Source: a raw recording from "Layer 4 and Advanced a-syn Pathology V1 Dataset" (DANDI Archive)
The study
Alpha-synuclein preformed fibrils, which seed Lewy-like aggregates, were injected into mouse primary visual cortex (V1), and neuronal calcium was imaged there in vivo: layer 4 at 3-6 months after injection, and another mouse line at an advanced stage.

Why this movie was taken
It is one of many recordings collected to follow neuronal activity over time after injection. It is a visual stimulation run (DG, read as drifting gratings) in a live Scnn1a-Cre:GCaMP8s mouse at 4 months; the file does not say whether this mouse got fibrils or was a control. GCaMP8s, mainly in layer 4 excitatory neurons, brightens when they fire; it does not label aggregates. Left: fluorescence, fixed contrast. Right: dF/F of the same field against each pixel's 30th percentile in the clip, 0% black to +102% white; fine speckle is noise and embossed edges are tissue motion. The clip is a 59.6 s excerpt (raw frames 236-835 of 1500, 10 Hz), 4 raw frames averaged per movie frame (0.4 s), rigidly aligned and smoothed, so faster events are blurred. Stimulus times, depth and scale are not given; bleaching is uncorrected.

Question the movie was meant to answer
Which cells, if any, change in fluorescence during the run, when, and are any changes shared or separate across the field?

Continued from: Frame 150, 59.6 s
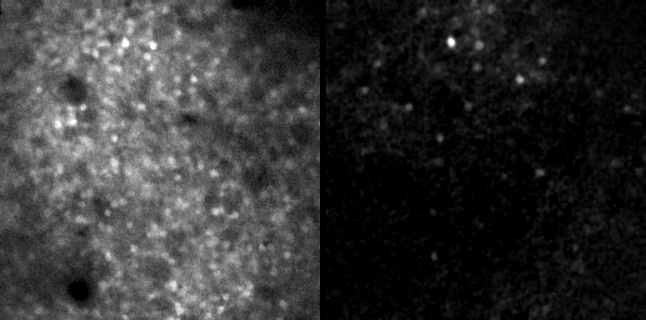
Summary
Layer 4 excitatory neurons receive thalamic input and excite one another, while local inhibition limits who fires. Spiking admits calcium, GCaMP8s brightens, and the signal fades as calcium is cleared. Two kinds of activity overlapped here. Shared neuropil calcium, from many dendrites, axons and out-of-focus cells, was highest at 0.4 s and then rose and fell repeatedly. Abrupt rises at 2.8, 4.4, 7.6, 10.0, 19.2 and 27.6 s mostly decayed in steps over one to two seconds, later rises peaked at 35.2, 40.0 and 52.8 s, and lulls separated them (29-34 and 45-48 s the longest), at irregular intervals. Individual somata followed their own schedules. Some flared briefly (5.2 s); others stayed bright for seconds, such as the cell right of the broad central focus (20-28 s) and a far-left cell (29-37 s). Neighbours often handed activity over. In later recoveries a few neurons brightened before the whole field did (34.4, 50.4 and 58.4 s). Motion, and perhaps brightness or focus changes, altered the shared signal; bleaching alone does not explain it, because the last troughs were shallower than the one at 46-48 s.

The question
The movie answers this partly. Dozens of scattered somata changed, mostly for one to several seconds, alongside a shared neuropil fluctuation. At 0.0 s about a dozen cells stand out over clearly raised neuropil; by 8.8 s most have faded and others are active. At 26.0 s a few somata are bright although neuropil is at baseline, and at 46-48 s one stays active while everything else is quiet: the clearest evidence of separate firing. At 59.6 s a top-field group leads while most of the lower field is quiet. The separate changes are convincing; the size of the shared ones is not, because vessel-like patches brighten and dim with them, which scattered light, brightness or focus changes could each produce. A spontaneous run of the same mouse a month earlier shows shared swings of similar size and lulls at least as deep, so gratings are not needed for them. Without stimulus times or treatment, tuning and any alpha-synuclein effect remain unanswered.

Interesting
1. A scattered group active at 0.0 s, including the upper cell of the close pair, two far-left somata and several on the right, is partly active again, more weakly, at 34-38 s (pattern correlation about 0.5, against about zero or below at 11-29 s and after 44 s). Three cells, far left, right and near the top, also emerged together at 28.8 s and again at about 51 s. This could be a co-tuned ensemble recalled by the same grating, or a spontaneous one; layer 2/3 of visual cortex shows both kinds [PMC8376248]. Fine tissue structure stayed stable, so a return of the focal plane is a less likely explanation. Fairly confident in the recurrence, not the cause. Test: correlate extracted traces, with shuffled controls, against stimulus order.

2. Upper-field neurons preceded the shared rise at 50.4-52.8 s and again at 58.4-59.6 s, led by different neighbouring cells. They may have lower thresholds, earlier input, or mark a travelling wave. Low confidence, since motion accompanied the first and earlier rises (7.6, 27.6 s) were strongest in the lower field. Test: unaveraged 10 Hz onset times, faster imaging, retinotopic mapping, and pupil and running records.

3. Some neurons stayed active through lulls, such as the far-left soma (29-34 s) and the one above the lower-left vessel-like patch (45-48 s). They may be weakly coupled to the population, or abnormally excitable; after striatal fibril injection, layer 2/3 somatosensory neurons became more active and more synchronous [PMC8643497], but that is another layer and region. Fairly confident in the activity, not its meaning. Test: neuropil-corrected population coupling across sessions, then aggregate staining in matched cells.

